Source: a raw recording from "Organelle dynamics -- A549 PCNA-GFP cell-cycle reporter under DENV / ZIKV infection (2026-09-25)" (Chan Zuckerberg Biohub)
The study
Live A549 human lung adenocarcinoma cells with endogenously tagged PCNA-GFP, a reporter of DNA replication foci in S phase, were left uninfected (well C2) or infected with dengue (C3) or Zika virus (C4), each virus at MOI 5, and imaged on the mantis correlative label-free and light-sheet microscope. 70,000 cells were seeded per well; 33 fields were filmed per condition.

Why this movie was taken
It is one Zika field (well C4) of this collection, made to follow the cell-cycle marker and label-free cell appearance over time with and without infection. It was not chosen for what it shows. Left: PCNA-GFP (white), a projection that may not span the cells' whole depth, reduced in size, gamma 0.55; the brightest parts can saturate. Right: label-free phase of the same field, one plane. No channel reports which cells are infected. 91 frames, 30 min apart, from 3 to 48 h after infection, so virus addition is not filmed; 0.227 µm per pixel. Contrast is fixed across the movies; bleaching, drift and focus are not corrected. Fields of one well can overlap and are not independent replicates.

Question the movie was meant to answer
How, if at all, do the PCNA signal, cell division and cell shape change over this period in a Zika-exposed well, compared with uninfected and dengue wells?

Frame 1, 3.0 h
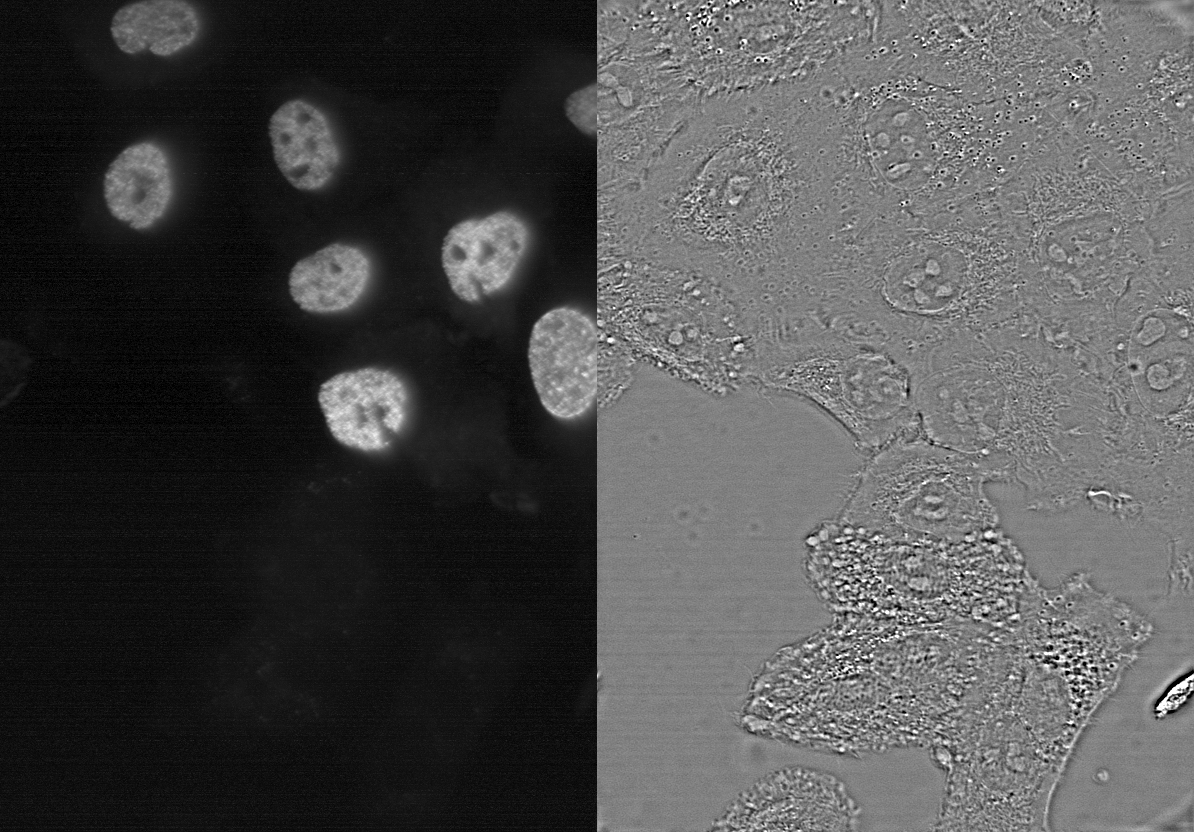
These A549 lung carcinoma cells form a patchy epithelial sheet with open, cell-free ground along its lower side. PCNA is the sliding clamp that holds DNA polymerases on the template. It is spread through the nucleus in G1 and G2, gathers into replication foci in S phase, and disperses through the cell when the nuclear envelope breaks down at mitosis. Zika, in contrast, replicates on ER membranes in the cytoplasm, so any effect on PCNA would be indirect, through cell-cycle control, stress or death.

At 3 h the attached cells are spread, and none is clearly rounded for division. About eight nuclei carry strong PCNA-GFP, with dark holes matching the nucleoli seen in phase. Most have a mottled signal that does not securely separate G1, G2 and early S. The large nucleus at the field edge has fine bright puncta and a brighter rim, so it is probably in S phase.

Several cells, including the whole lower group, have almost no PCNA-GFP. They may be untagged, quiescent with little PCNA, or outside the projection. Some of these are packed with granules or vesicles. At 3 h that is early for Zika-driven remodelling, so this variation may well predate infection, and nothing here shows which cells are infected.

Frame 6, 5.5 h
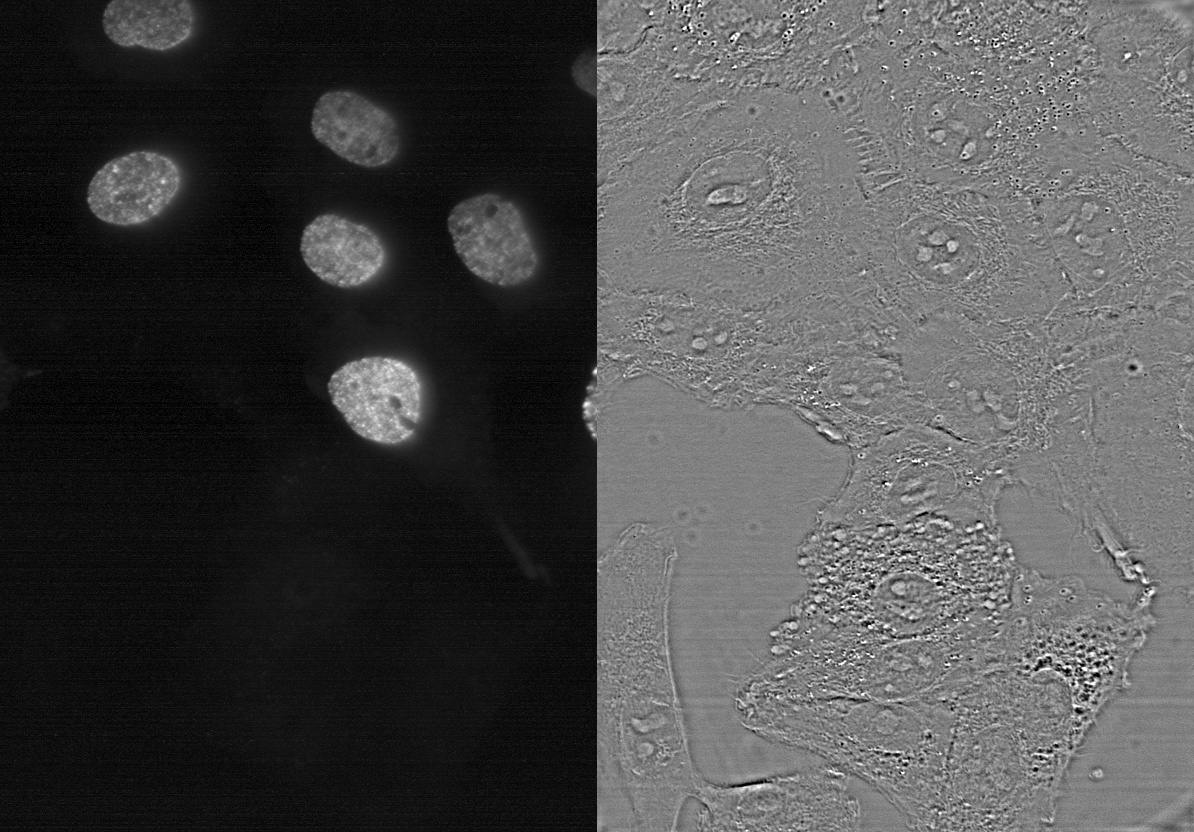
At least two cells are moving through S phase. The edge cell's PCNA has gathered into coarser, brighter foci along the nuclear rim, even as the nucleus slides out of view. This supports the earlier S-phase call and fits a shift toward replicating peripheral, mid-to-late heterochromatin. The upper-left nucleus, at first mottled, shows discrete puncta by 5.5 h, so PCNA is probably loading onto active forks there. The brightest nucleus turns more finely granular, possibly early S.

The rightmost complete nucleus keeps strong PCNA through 5.0 h, then loses about half its signal within 30 min. The upper-central nucleus dims by about a quarter at the same moment, while the others barely change. Two neighbouring cells dimming together, without cytoplasmic PCNA or rounding, points to a local shift in imaged depth or illumination rather than mitosis, though real PCNA loss is not yet excluded.

An elongated cell almost without PCNA-GFP crawls into the open ground, while the granular cell beside the sheet stays attached and the cell below it becomes smoother and flatter. None of this requires infection.

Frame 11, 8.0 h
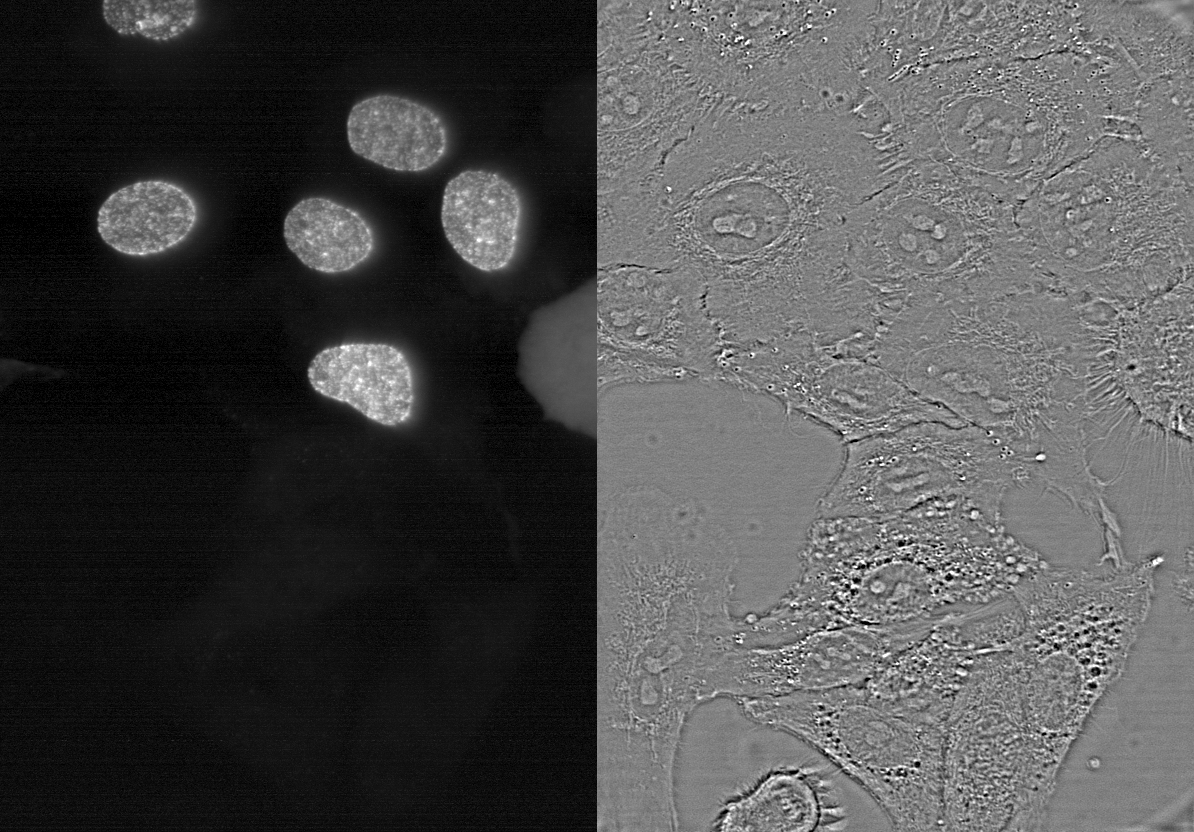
Two cells round up, and one is clearly entering mitosis. At 8.0 h the cell at the edge of the open ground has PCNA spread evenly through its whole rounded body, as expected once the nuclear envelope breaks down and PCNA mixes with cytoplasm. It has pulled in its margins, leaving radial retraction fibres anchored to the substrate; none of this was visible at 7.5 h. It may be the late-S cell that left view nearby, but the link is unproven. The lower cell thickens gradually, then contracts sharply by 8.0 h. With almost no PCNA-GFP, mitosis is only probable, and detachment remains possible.

Meanwhile replication spreads through the sheet: most tagged nuclei now carry discrete foci, and the upper-left nucleus gains a bright rim, consistent with progress into mid S phase. The rightmost complete nucleus regained its PCNA by 6.0 h, so its earlier dimming was probably a depth shift, not lasting loss. Cycling continues, although infection status is unknown.

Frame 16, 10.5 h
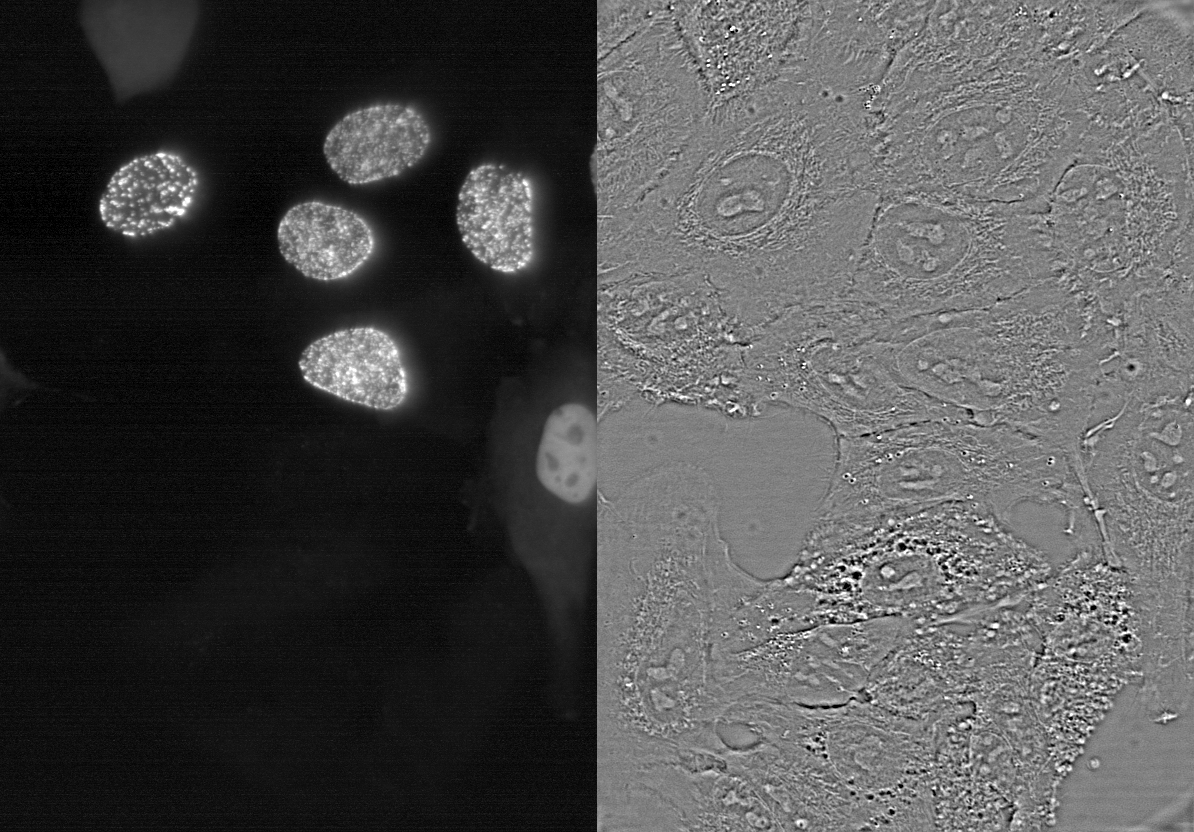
Division and DNA replication continue side by side. The mitotic cell at the sheet's right margin exits mitosis: it blebs and respreads from 8.5 h, and by 9.0 h a nucleus has re-formed and is importing PCNA. That nucleus then enlarges, with smooth PCNA and dark nucleolar holes as expected in G1; any sister lies out of view. At the top edge, late-S-like foci give way to smooth nuclear PCNA by 9.5 h, then to a uniform signal through a tapered cell at 10.5 h, probably envelope breakdown. If this is one cell, its G2 was unusually short, and the edge makes its identity uncertain.

The lower rounded cell respreads, so detachment now looks unlikely. Two nearby cells contract into paired round bodies at 8.5 and 9.0 h, then flatten within 30 min, probably rapid divisions. If so, their faint PCNA-GFP reflects poor tagging rather than quiescence.

The upper-left nucleus develops large, separate foci, consistent with late S, while the rightmost S-phase nucleus coarsens behind it. Nothing shows a Zika-imposed block.

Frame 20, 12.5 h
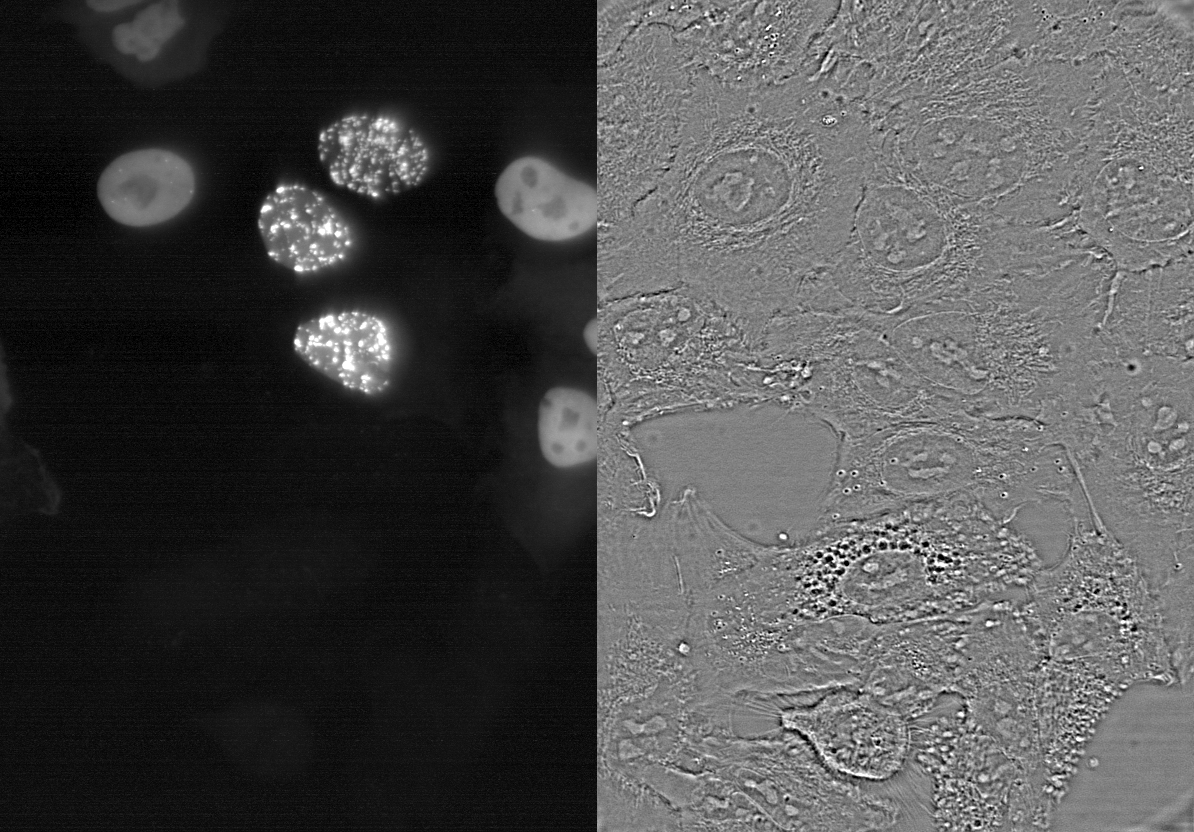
Two cells finish replicating their DNA, and three more approach that point. The upper-left nucleus goes from large foci to smooth PCNA, with a few tiny puncta, between 10.5 and 11.0 h, and the rightmost S-phase nucleus does the same between 11.5 and 12.0 h. Such an abrupt switch fits clamp unloading as the last forks finish. Both cells stay flat with intact nuclei, so they are in G2. The three central nuclei move from fine to fewer, coarser foci by 12.5 h, as expected in late S.

The top-edge cell did divide: paired round bodies at 11.0 h respread, and PCNA re-enters a small, lobed nucleus from 11.5 h, with a probable sister at the edge. Among the poorly tagged cells, one contracts between 12.0 and 12.5 h, leaving retraction fibres and faint diffuse PCNA-GFP. It is probably entering mitosis.

A faintly tagged cell extends a ruffled margin into the open ground. S phase and division still proceed in this Zika-exposed field, although infection remains unproven.

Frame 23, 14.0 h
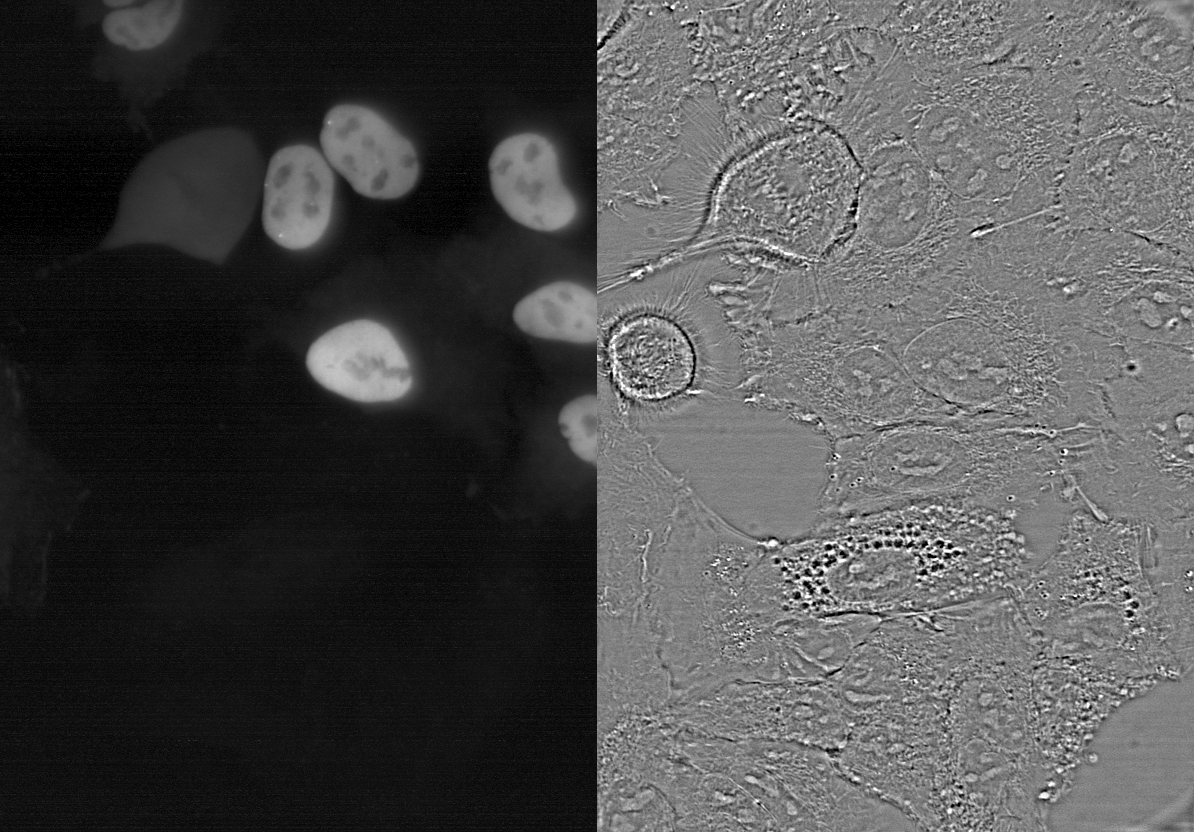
The three central cells finish S phase within about an hour of each other. Two nuclei lose nearly all their coarse PCNA foci by 13.0 h; the third still has fewer, scattered foci then and is smooth by 13.5 h. All show even nuclear PCNA around dark nucleoli, as expected when clamps unload and the cell enters G2. A few tiny puncta persist in two of them, perhaps last replicating sites or repair.

The upper-left cell, smooth since 11.0 h, now enters mitosis. Its nucleus is still intact at 13.5 h; by 14.0 h PCNA fills the whole contracted body, dimmer because it has diluted into the cytoplasm. Its G2 therefore lasted roughly 2.5–3.5 h, with no sign of a long G2 arrest.

The poorly tagged cell that contracted at 12.5 h respreads by 13.0 h, but no daughters can be resolved. Another poorly tagged cell is rounded at the upper-left edge at 13.0 h and flat again by 13.5 h. A third thickens at 13.5 h and is round, with retraction fibres, by 14.0 h. Both are probably mitotic, though PCNA-GFP cannot confirm this. Whether any of these cells is infected remains unknown.

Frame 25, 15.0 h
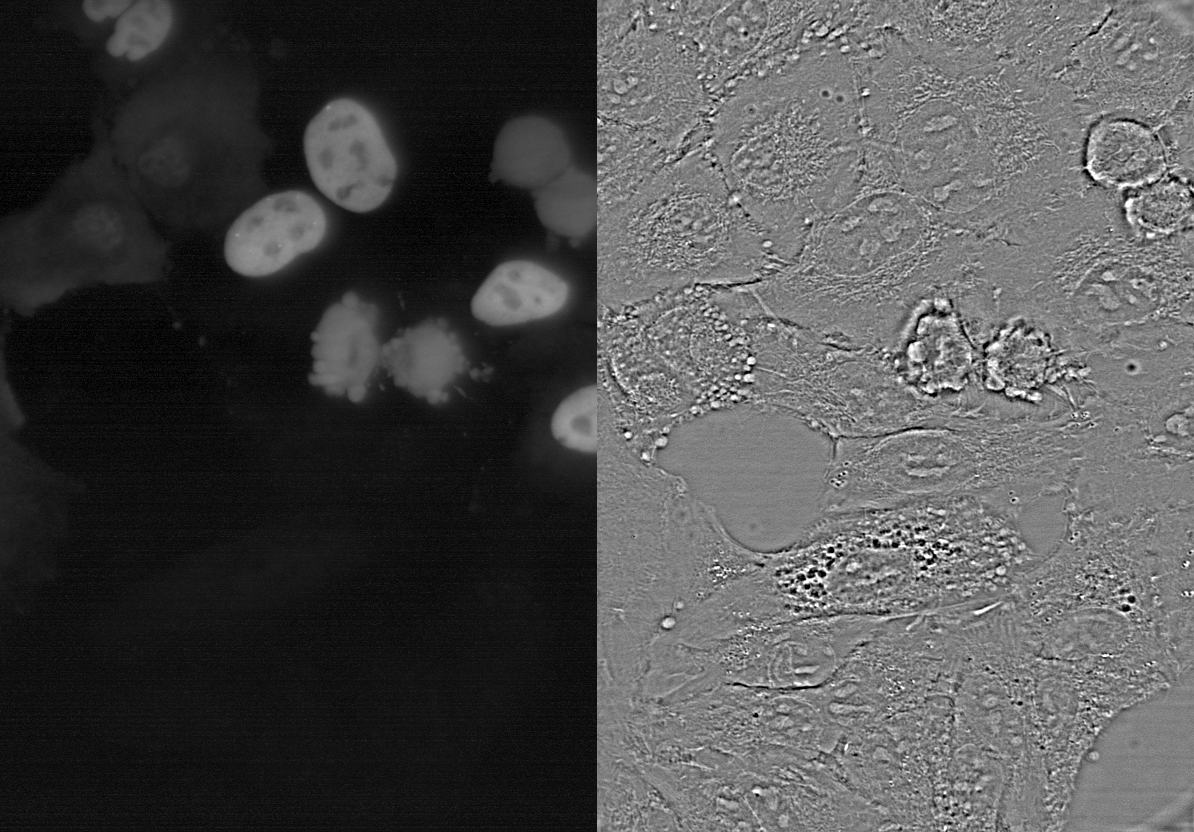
Three cells divide, at staggered stages, so this part of the sheet passes from G2 into mitosis without an evident block. The upper-left cell's two daughters are already flattening at 14.5 h. By 15.0 h each has a faint nucleus slightly brighter than its cytoplasm, as expected when a new envelope forms and PCNA import resumes.

The upper-right G2 cell loses its nuclear boundary by 14.5 h, diluting PCNA through a contracted body, and is paired round daughters by 15.0 h. The brightest central nucleus becomes mottled and its nucleolar holes fade at 14.5 h while PCNA stays largely nuclear. That fits prophase chromatin condensation. Thirty minutes later it is two vigorously blebbing bodies, probably late anaphase or cytokinesis: the equal pair and darker, PCNA-poor bands, likely chromosomes, argue against apoptosis.

The poorly tagged round cell respreads with beaded margins, probably after mitosis. Two central neighbours remain smooth, with tiny puncta, consistent with G2.

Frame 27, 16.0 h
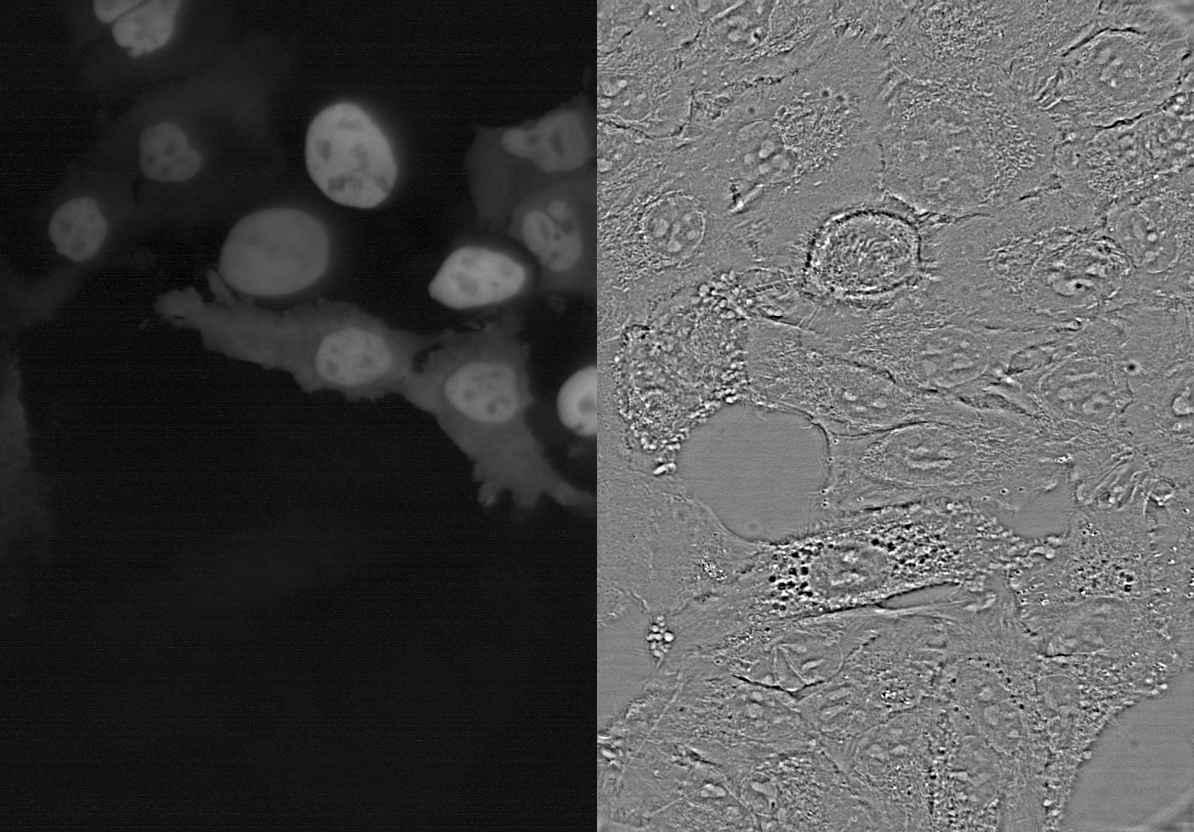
The sheet completes three divisions as another cell enters mitosis. The blebbing pair has flattened by 15.5 h into two joined cells whose nuclei have re-formed, with much PCNA still in the cytoplasm. By 16.0 h their nuclei are larger and brighter against the cytoplasm, with dark nucleolar holes, as expected when PCNA import and nucleolar reassembly follow mitosis. This settles the earlier call as division, not apoptosis.

The upper-right daughters also respread by 15.5 h, though their nuclei are lobed, a common shape just after envelope reassembly. The upper-left daughters are further along, with compact, smooth nuclei as expected in early G1.

The lower-left of the central G2 neighbours loses its clear nucleolar holes by 15.5 h while PCNA stays nuclear, consistent with prophase. At 16.0 h PCNA fills its rounded body, so the envelope has broken down after a G2 of roughly 2–3.5 h. Its large upper neighbour remains in G2. No cell-cycle block is evident, though infection status remains unknown.

